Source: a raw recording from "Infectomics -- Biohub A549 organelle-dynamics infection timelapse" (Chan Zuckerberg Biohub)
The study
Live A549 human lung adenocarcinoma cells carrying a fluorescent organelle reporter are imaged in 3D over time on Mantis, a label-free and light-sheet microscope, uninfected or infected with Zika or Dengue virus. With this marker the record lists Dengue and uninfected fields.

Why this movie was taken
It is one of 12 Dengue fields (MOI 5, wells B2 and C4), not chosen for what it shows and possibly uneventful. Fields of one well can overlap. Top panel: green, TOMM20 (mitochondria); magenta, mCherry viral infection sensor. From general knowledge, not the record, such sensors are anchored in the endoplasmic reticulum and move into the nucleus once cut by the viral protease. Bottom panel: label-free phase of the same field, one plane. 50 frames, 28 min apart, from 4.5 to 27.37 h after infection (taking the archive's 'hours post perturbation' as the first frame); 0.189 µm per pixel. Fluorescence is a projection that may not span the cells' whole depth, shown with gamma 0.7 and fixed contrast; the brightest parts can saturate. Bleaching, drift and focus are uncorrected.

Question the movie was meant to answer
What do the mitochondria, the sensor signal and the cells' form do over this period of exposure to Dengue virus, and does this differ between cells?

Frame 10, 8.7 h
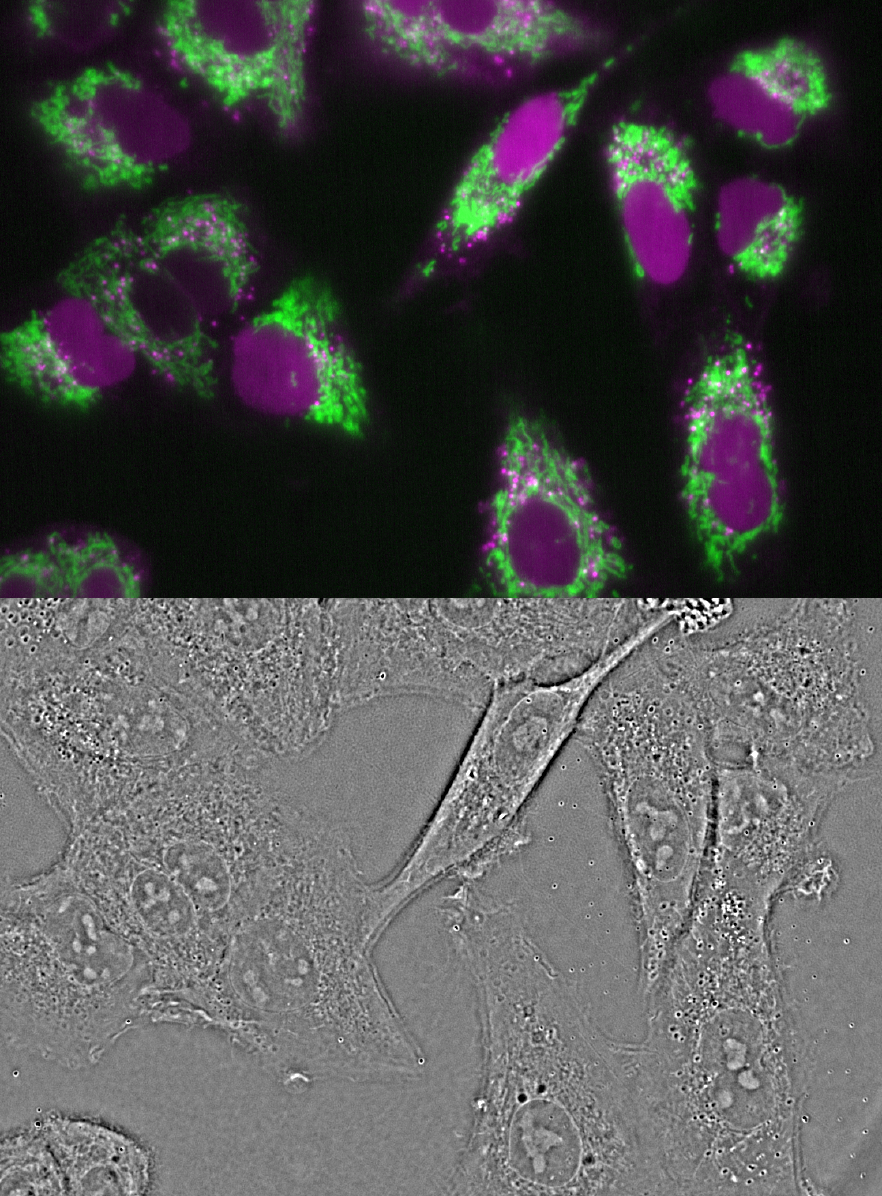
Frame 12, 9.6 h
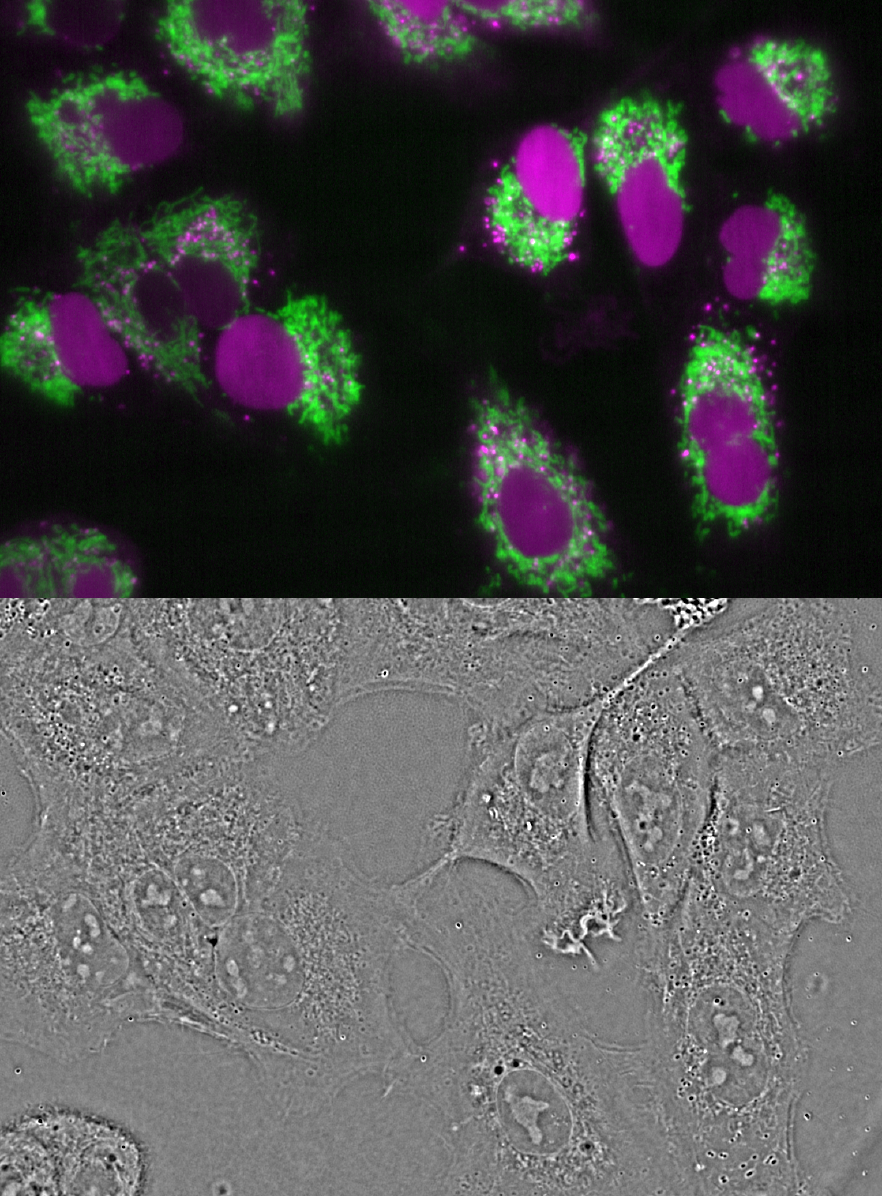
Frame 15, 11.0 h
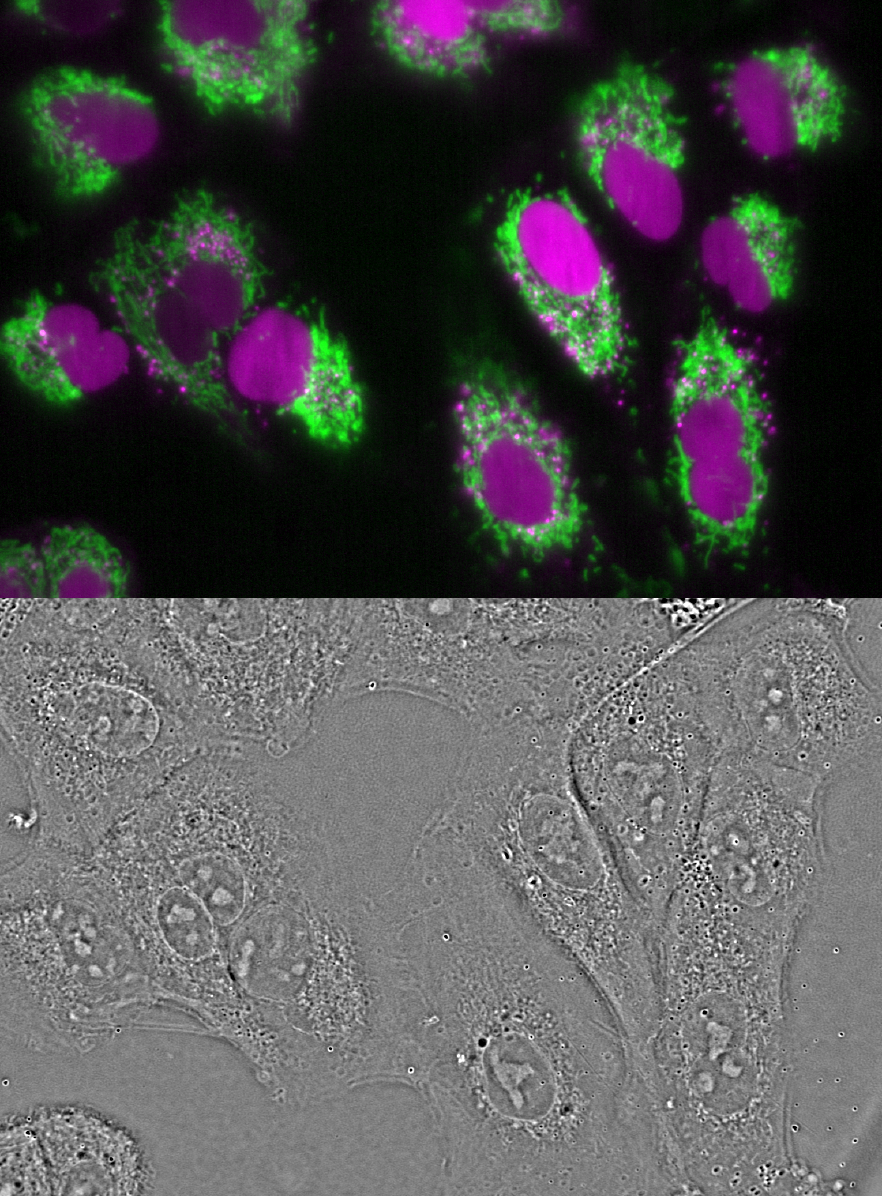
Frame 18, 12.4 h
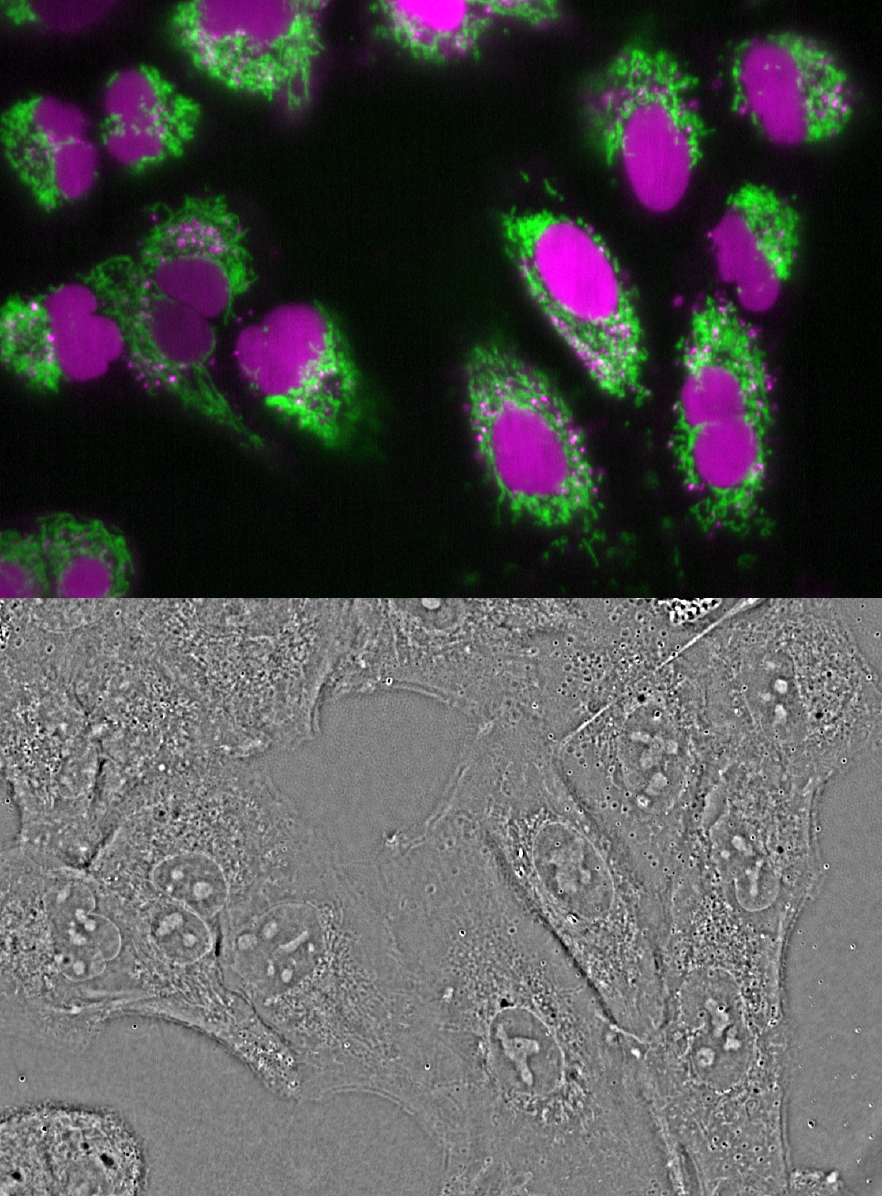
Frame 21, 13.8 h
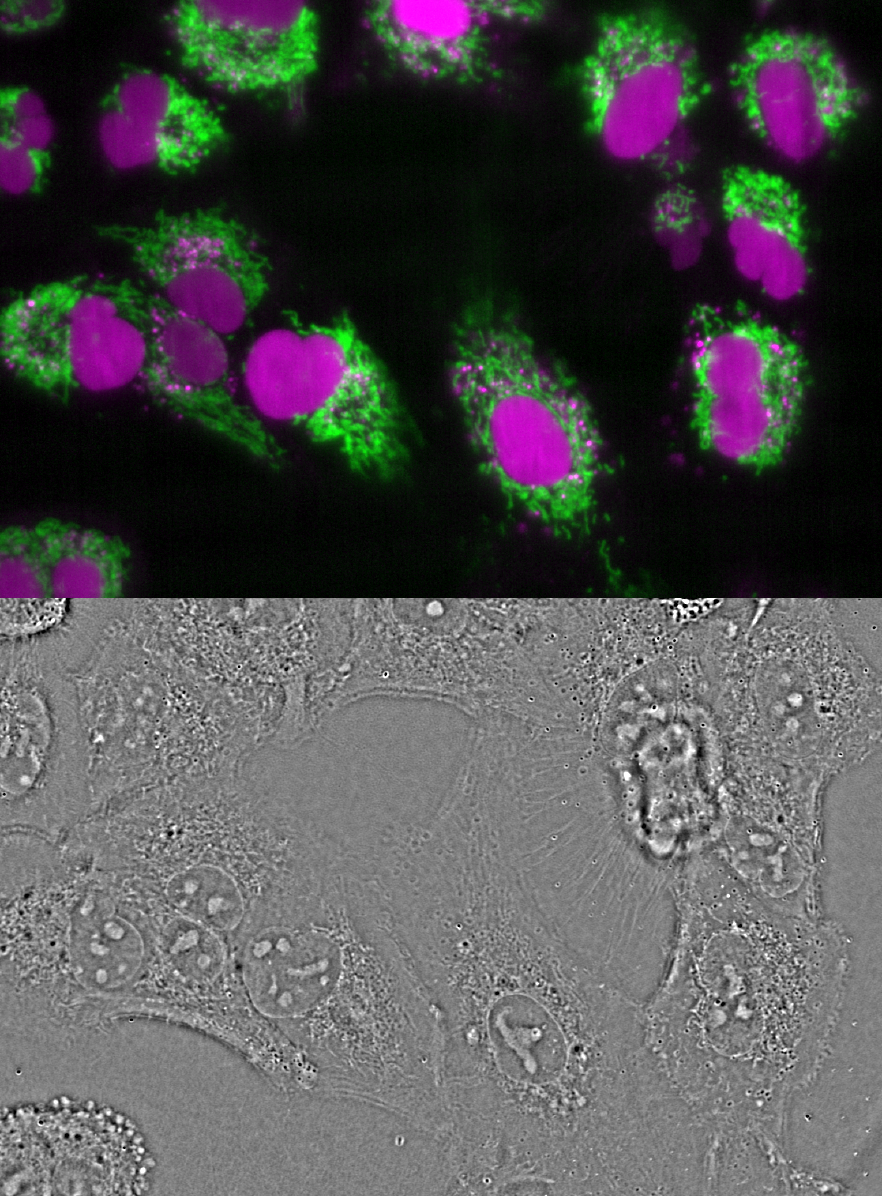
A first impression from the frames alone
Every division falls before about 16.6 h; none is seen in the last 10.8 h. Seen in frames: three clear divisions and one probable one between 7.8 and 16.6 h. After that, no mitotic rounding or new daughter pair appears, although well over ten cells are in view and most stay flat and motile. Established knowledge: A549 cells double in roughly a day, so further divisions would be expected in 10.8 h. Inference: the silence starts soon after nuclear mCherry becomes strong in most cells, so a delayed cell-cycle block could follow viral protein production. Light dose, crowding or small numbers could also explain it. The notes treat divisions one by one and do not report this timing.

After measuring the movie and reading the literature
Dengue-exposed cells still divide after 17 hours
In this one field no cell divides after about 16.6 hours of Dengue exposure, but 8 of 28 divisions in three sister Dengue fields come later, some in cells with a strong infection signal, so the silent stretch does not show that the virus stops division at that time.

First, what failed. The test that the claim needs, division stopping near 17 h in other Dengue fields, came out against it. Blinded counts, a cell-cycle marker and the remaining fields could not be used here.

The observation itself is right for this field. All four divisions (three clear, one probable) come by 16.6 h and none in the following 10.8 h. Late round bodies are dying cells. Contrast is steady and no frames repeat. The phase panel is one plane, so a cell rounding above focus could be blurred, but rounding cells are easily seen earlier and in controls; the fluorescence projection could hide detail but was not the basis of the counts. The excerpt matters more: one field with 13-17 segmented nuclei, with the cut at the last event. At the sister Dengue fields' late rate zero has a probability of 0.15; under an assumed 24 h doubling it is 0.018.

In three other Dengue fields 8 of 28 events come after 16.6 h: about three at 17.1-18.0 h in C4_000001, one near 18 h in B2, and three at about 19-22 h in C4_000000 plus a rounding at 27.4 h. One parent ranked 18 of 20 in nuclear sensor, and the probable frame-20 parent in the main movie 19 of 19. Several others ranked low or middle, so sensor-bright cells can divide, but a partial effect is not excluded.

The two uninfected fields opened divide to the end at similar confluence, which argues against light dose or crowding alone. There is a weaker, later pattern: after 21.8 h, 1 of 32 Dengue events (a rounding, not a completed division) against 5 of 18 uninfected (p=0.018). Corrected for choosing the cut it is 0.07, and tests of the whole distribution give 0.25 and 0.30. Counts were unblinded and fields share wells. It coincides with blebbing death in the Dengue fields, so cytopathic effect is the simplest inference, but no cause was tested.

No division timing is in the record and no paper was found. The nearest paper opened, PMC5180086, already shows reduced proliferation and faulty mitosis for Zika in neural progenitors. What would be left as new is only the possible late fall in Dengue-exposed A549, which needs a count per cell-hour over all fields with bins fixed in advance and cells sorted by nuclear sensor.

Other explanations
Not mutually exclusive, so these do not sum to one.
1) Block from about 17 h after protease activity: against, 8 of 28 later events in other Dengue fields, some sensor-bright; for, this field's zero, and dim parents among several early divisions. About 0.08.
2) Real fall after about 20-22 h in Dengue fields: for, 1 of 32 Dengue events against 5 of 18 uninfected after frame 38 (Fisher p=0.018), with blebbing deaths at the same time. Against: corrected for choosing the cut p=0.07; whole-distribution tests p=0.25 and 0.30; cuts at frames 24, 27, 42 and 44 give p=0.13-0.21; fields are not independent; one late rounding. About 0.35.
3) Light dose alone: against, 2 of 2 uninfected fields divide to the end. About 0.05.
4) Crowding: texture-based confluence 0.87-0.91 in the main movie late, 0.87-0.95 in dividing uninfected fields. About 0.05.
5) Focus or 28 min sampling missing mitoses: contrast stable; mitoses were found by the same eye and detector earlier and in controls. About 0.05.
6) Sensor expression: B2 lacks the sensor and also has none after 18 h. Unlikely.

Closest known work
PMC5180086 (opened, passages), the nearest: Zika in human neural progenitors halves Ki-67-positive cells, lowers thymidine incorporation and raises abnormal mitoses, with live imaging from 24 to 72 h. Same: flavivirus, time-lapse, less proliferation with death. Different: Zika, neural progenitors, later window, no stop at a fixed hour. Left as new here: nothing established; only a possible late fall in Dengue-exposed A549.
PMC9640912 (opened, passages): Dengue protease-cleaved nuclear reporter filmed in U2OS cells, nuclear signal rising linearly; the passages returned do not report division timing.
PMC3360651 (not opened, abstract): RSV matrix protein causes G1 arrest in A549; same cells, different virus.
Searches on Dengue and the cell cycle returned nothing direct on division timing; that is not proof of absence.

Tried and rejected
Needed but not possible here: blinded counts over all 24 fields, cell-cycle marker, infection stain, full-size views for a stricter count (picture limit reached).
The automated rounding detector flags many hand-counted events but also ruffles, debris and motile edges, so it was not used for rates. One parent match (C4_000000 frame 49) was 25 px off and was not relied on. Nuclear segmentation splits and merges some nuclei; B2 and uninfected cell numbers were judged by eye, so the per-cell-hour test (p=0.024 after frame 38, 0.17 after 17 h) is approximate. At the 17 h cut pooled Dengue and uninfected do not differ (8 of 32 vs 8 of 18, p=0.21). C4_000000 frames 35-36 (three lobes, a two-nucleus daughter) and C4_000001 frames 18-22 look like abnormal divisions; their frequency was not compared with controls.

